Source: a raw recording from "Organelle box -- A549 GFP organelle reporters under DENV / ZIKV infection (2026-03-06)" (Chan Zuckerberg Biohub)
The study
Live A549 human lung adenocarcinoma cells, each well carrying one GFP-tagged organelle marker (MAP4, TOMM70, VPS35, ATG101, ATP1B3 or PEX3), were imaged in 3D every 6 h on a spinning-disk confocal, with Dengue virus, with Zika virus, or uninfected (two wells).

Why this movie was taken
It is one of 9 Dengue fields (well C6) with the PEX3 marker; 8 Zika and 17 uninfected fields share its layout and fixed contrast. Left: GFP-tagged PEX3, a peroxisome marker, as the archive's maximum projection, which may not span the whole cell depth; gamma 0.7, reduced in size, brightest parts can saturate. Right: label-free phase, one plane, reconstructed from brightfield. Scale 0.353 µm per pixel. Only 4 frames, at 0, 6, 12 and 18 h after the first; filming began a few hours after virus was added, exact delay and dose not given. No channel reports which cells are infected. Cells can move, divide or detach unseen between frames. Bleaching, drift and focus are uncorrected. Fields of one well may overlap and are not independent replicates. The field was not chosen for what it shows and may be uneventful.

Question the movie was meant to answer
Do the number, brightness or distribution of PEX3-labelled peroxisomes, or the shape and number of cells, change over 18 h in a Dengue-exposed well, and does any change differ from uninfected or Zika wells?

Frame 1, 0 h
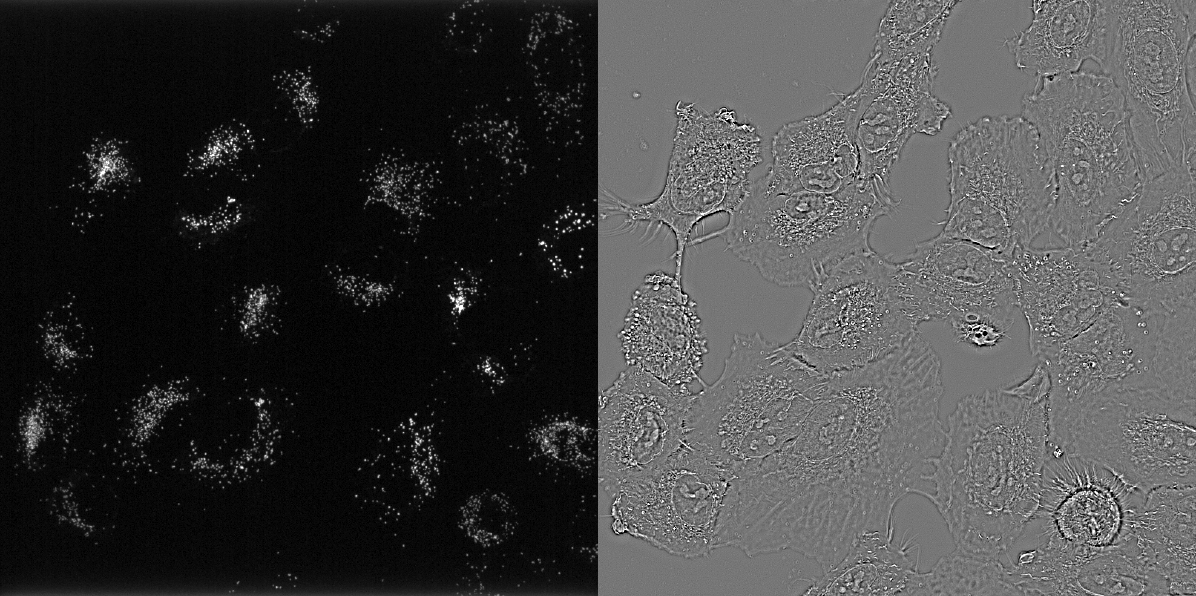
These A549 cells carry GFP on PEX3, a peroxisomal membrane protein that receives newly made membrane proteins from their carrier PEX19, so each punctum approximates one peroxisome. Peroxisomes oxidise fatty acids and handle hydrogen peroxide; they move on microtubules and multiply by division. They also carry MAVS, which relays viral RNA sensing into interferon responses. In other work, Dengue, West Nile and Zika infection reduced peroxisome number. Their capsid binds PEX19, but Zika capsid still depleted peroxisomes when that binding was abolished, so the route is disputed [PMC8874546]. This experiment asks whether Dengue thins, dims or rearranges that population.

At this early stage the peroxisome population looks intact. Most cells hold many separate puncta, gathered in crescents or clusters beside the nucleus, probably near the microtubule-organising centre, with fewer toward the thin edges. Cells already differ: some have dense clusters, some sparse dim puncta, and a few have fewer, larger, brighter ones. That spread probably reflects reporter level, cell cycle and cell thickness, and cannot be assigned to infection.

The cells form a gapped sheet, mostly flat and spread, with clear nuclei and nucleoli. One has rounded up on radiating retraction fibres, its peroxisomes scattered around a darker centre, probably in mitosis. At the open edge, one cell has a contracted body and long branched processes, as a migrating or partly retracting cell would, and a neighbour is contracted and studded with blebs. A small dense clump lying in the central gap is probably a dead-cell remnant. Contracted, blebbed cells also occur in uninfected wells at this time, so nothing yet indicates Dengue damage.

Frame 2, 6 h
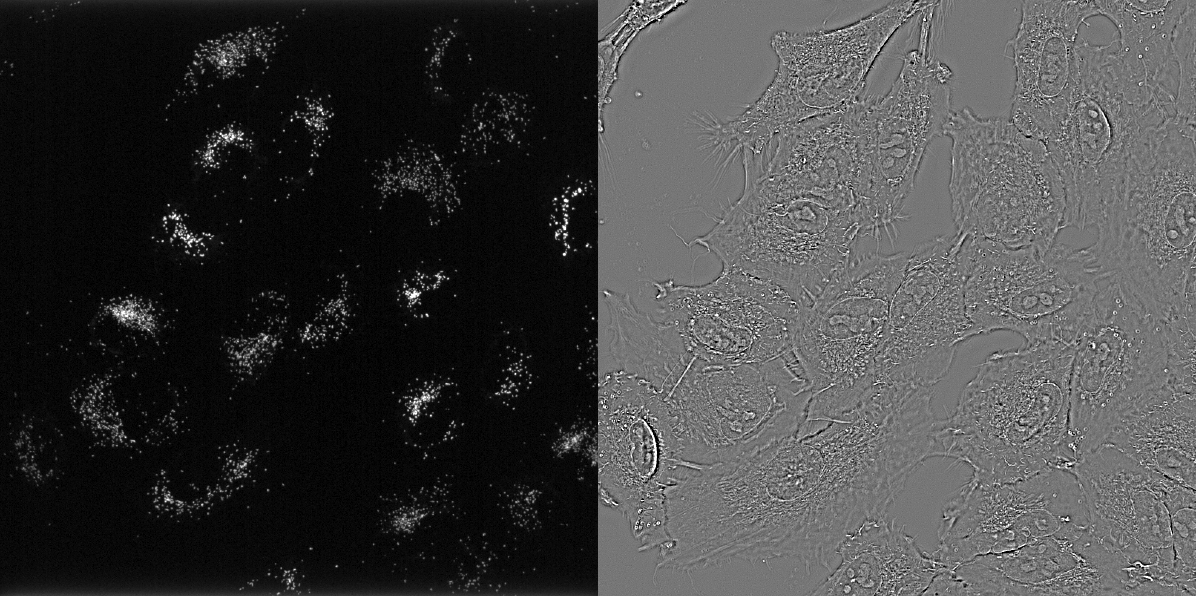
Over these 6 h the cells keep crawling, spreading and reshaping while their peroxisome population holds up; the sheet widens from about 82 to 87% of the field. Most cells still carry many separate PEX3 puncta beside the nucleus, without obvious thinning or diffuse signal. If Dengue capsid is already disturbing peroxisome formation, its effect on this marker is not yet visible; existing peroxisomes could outlast a block on new import.

Organelle position follows each cell's geometry. One central cell's compact cluster has loosened into a broader group, with puncta scattered around the nucleus and the total signal unchanged. In its upper neighbour, the crescent of already coarse puncta has drawn slightly together and gained about half again in signal, possibly from a thicker cell, more peroxisomes within the projected depth or more reporter. One cell's change cannot be assigned to infection.

The contracted cells are no longer recognisable. The branched cell's site is now largely bare, while a well-spread cell with fringed edges and nearly the same PEX3 signal lies about 55–60 µm away, so that cell may have crawled off and spread rather than died. Flat cells cover the blebbed cell's site, but its own fate went unseen, and the dense clump in the central gap is gone. The rounded cell is also gone; flat neighbours there could include its daughters, but division itself went unseen.

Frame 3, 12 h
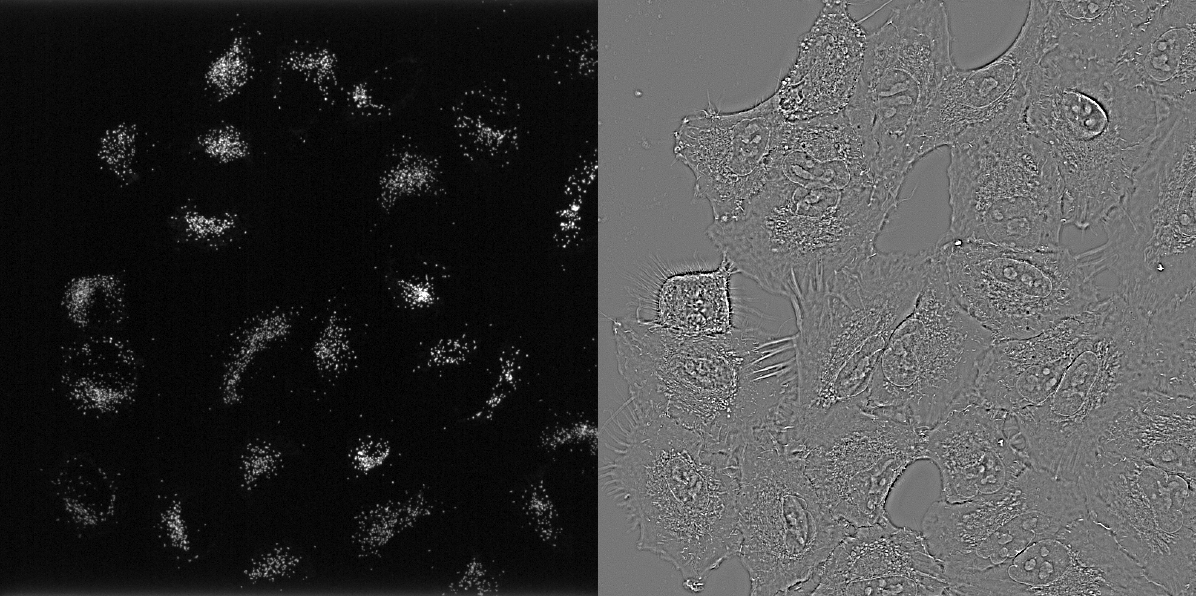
The cells have kept crawling and rearranging, but the sheet gains almost no ground, covering about 87% of the field as it did 6 h earlier. The opening among the central cells is covered, and a lower one has shrunk to a small hole. The upper gap remains open, and new substrate shows beside a contracted cell. Spreading in some places therefore balances withdrawal in others, and the sheet shows no net loss.

Peroxisomes persist as many discrete PEX3 puncta in nearly every cell, without evident thinning or cytosolic haze, so a defect in peroxisome formation strong enough to deplete them is still not apparent. Their arrangement keeps changing: several crescents are now compact patches, and one long arc follows an elongated nucleus. In the upper cell that brightened earlier, individual puncta are dimmer and a little closer together, yet their number and the cell's total signal hardly change. That suggests rearrangement or a shift in depth, not loss or fragmentation of peroxisomes.

One cell at the left edge of the sheet has contracted into a granular block on retraction fibres. Its peroxisomes still lie mostly to one side of a dark, probably nuclear space, so mitosis is not established; early rounding, retraction or stress could each explain it.

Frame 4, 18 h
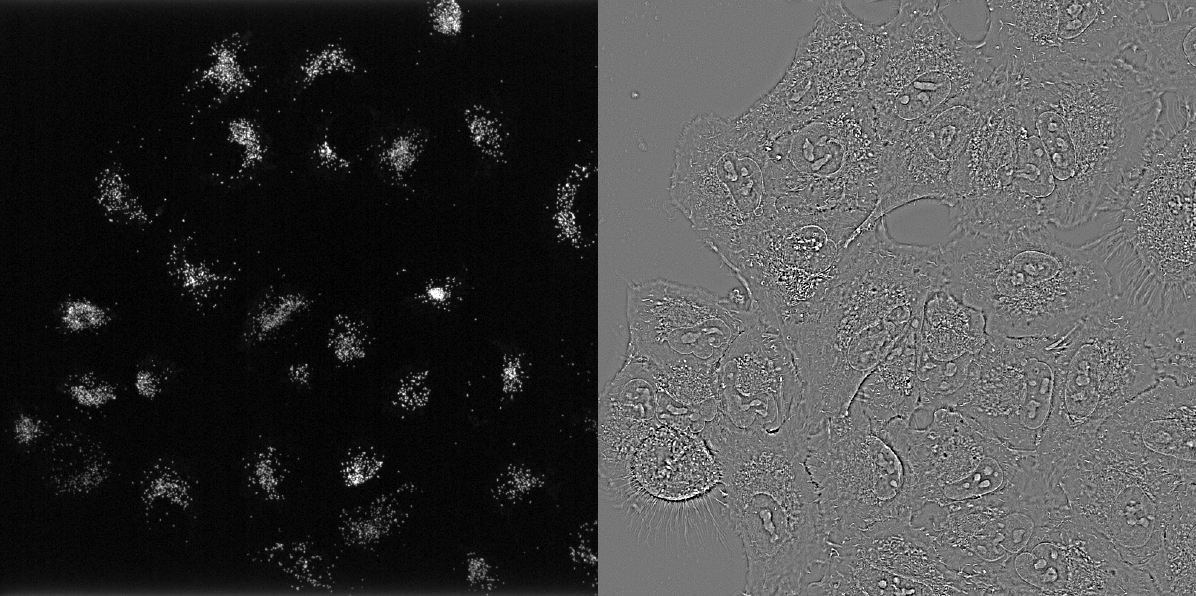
The sheet holds its ground, covering about 87% of the field as before, and shows no peroxisome collapse. More cells now share it: PEX3 clusters number about 29, against about 26 before. Resolved puncta fall by about 6% while total signal rises by about 7%, as expected when organelles crowd and overlap, so a small true loss would be hard to see.

The contracted cell at the left edge has given way to flat, compact cells with intact nuclei, and four PEX3 clusters occupy an area that held two. Division would fit, but the cluster nearest the contracted cell's place carries about the whole of that cell's signal, not half, so it may simply have respread while neighbours divided or moved in.

Just below, a previously spread cell has rounded on dense retraction fibres, baring substrate around it; mitotic entry is likely but unproven. Its puncta are dim and scattered, but a cell in that place was equally dim while flat at 12 h, so the dimness probably predates rounding. At the right edge, the cell with coarse puncta has also withdrawn its margin onto thick parallel fibres and turned granular, yet keeps its perinuclear crescent. Elsewhere, cells have closed the lower hole and shrunk the upper gap.

In one central-right cell, peroxisomes have packed into a tighter, saturated core, probably near the microtubule-organising centre, while its cell stays flat. Within this field, Dengue exposure shows no clear peroxisome loss by 18 h; infection status is needed to judge effects in single cells.

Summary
PEX3 sits in the peroxisomal membrane, where it receives membrane proteins carried by PEX19. GFP-PEX3 puncta therefore approximate individual peroxisomes, which oxidise fatty acids, handle peroxide and carry the antiviral relay protein MAVS. Microtubules position them, and division plus import maintains their number. At 0 h, most A549 cells hold many discrete puncta beside the nucleus in a gapped sheet covering about 82% of the field. By 6 h, cells have crawled and spread to about 87%, and crescents have loosened or tightened as they moved. By 12 h, inner gaps partly close while coverage stays level, and one cell at the left edge has contracted on retraction fibres. By 18 h, flat, compact cells occupy that site, whether by division, respreading or migration, while a neighbour has rounded and a right-edge cell has withdrawn onto fibres. PEX3 clusters, roughly one per cell, go from the mid to the high twenties. Their median footprint shrinks by about 13%, probably because crowding narrows each cell. Discrete peroxisomes persist throughout.

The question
This movie answers it partly. From 0 to 18 h, total PEX3 signal rises about 14% and individual puncta do not dim, while resolved puncta fall about 10%, probably in part because tighter clusters overlap. There is no diffuse signal and the sheet does not break down. Another Dengue field behaves similarly (puncta down 7%, signal up 4%). In one Zika field and three uninfected fields both rise (puncta by 15% and by 33–77%; signal by 29% and by 23–58%). The uninfected fields began sparser, at 64–75% coverage, and gained cells as they filled, so this difference cannot be credited to virus. Signal per cluster changes over overlapping ranges in all wells, and clusters shrink in uninfected and Zika fields too, so tightening is not Dengue-specific. This argues against a large, field-wide Dengue effect within 18 h, but not against loss in a few infected cells, late loss or slowed proliferation. Infection status is unknown, and too few wells were compared.

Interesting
1. Two unusual peroxisome patterns persist. A cell at the right edge keeps bright, coarse puncta, which become dimmer and more numerous by 18 h as its margin withdraws. A central-right cell has a bright, partly saturated cluster in every frame; it is looser at 6 h and tightest at 18 h, with no sustained rise in measured signal, so this is packing rather than a new bright response. Reporter dose, weak fission or centrosomal clustering could explain them; identity across frames is likely, not certain. Track every 10 min, then stain PMP70, DRP1, pericentrin and Dengue NS3.

2. Rounded cells at 0 and 18 h show peroxisomes spread around a darker interior. In dividing HEK293 and HeLa cells, peroxisomes gather at the spindle poles, which shares them equally between daughters [PMC2633614]; no paired poles are evident here. These cells may be at another stage, A549 cells may differ, or projection may hide the poles. Add DNA and tubulin markers with full-depth stacks.

3. Resolved puncta and total signal part ways in this field. Overlap in tight clusters would do this, but so would fewer peroxisomes each carrying more PEX3. Count in 3D at higher resolution, alongside Dengue staining. Nucleoli also look conspicuous at 18 h, but they do so in uninfected wells as well, so they are no sign of Dengue here.

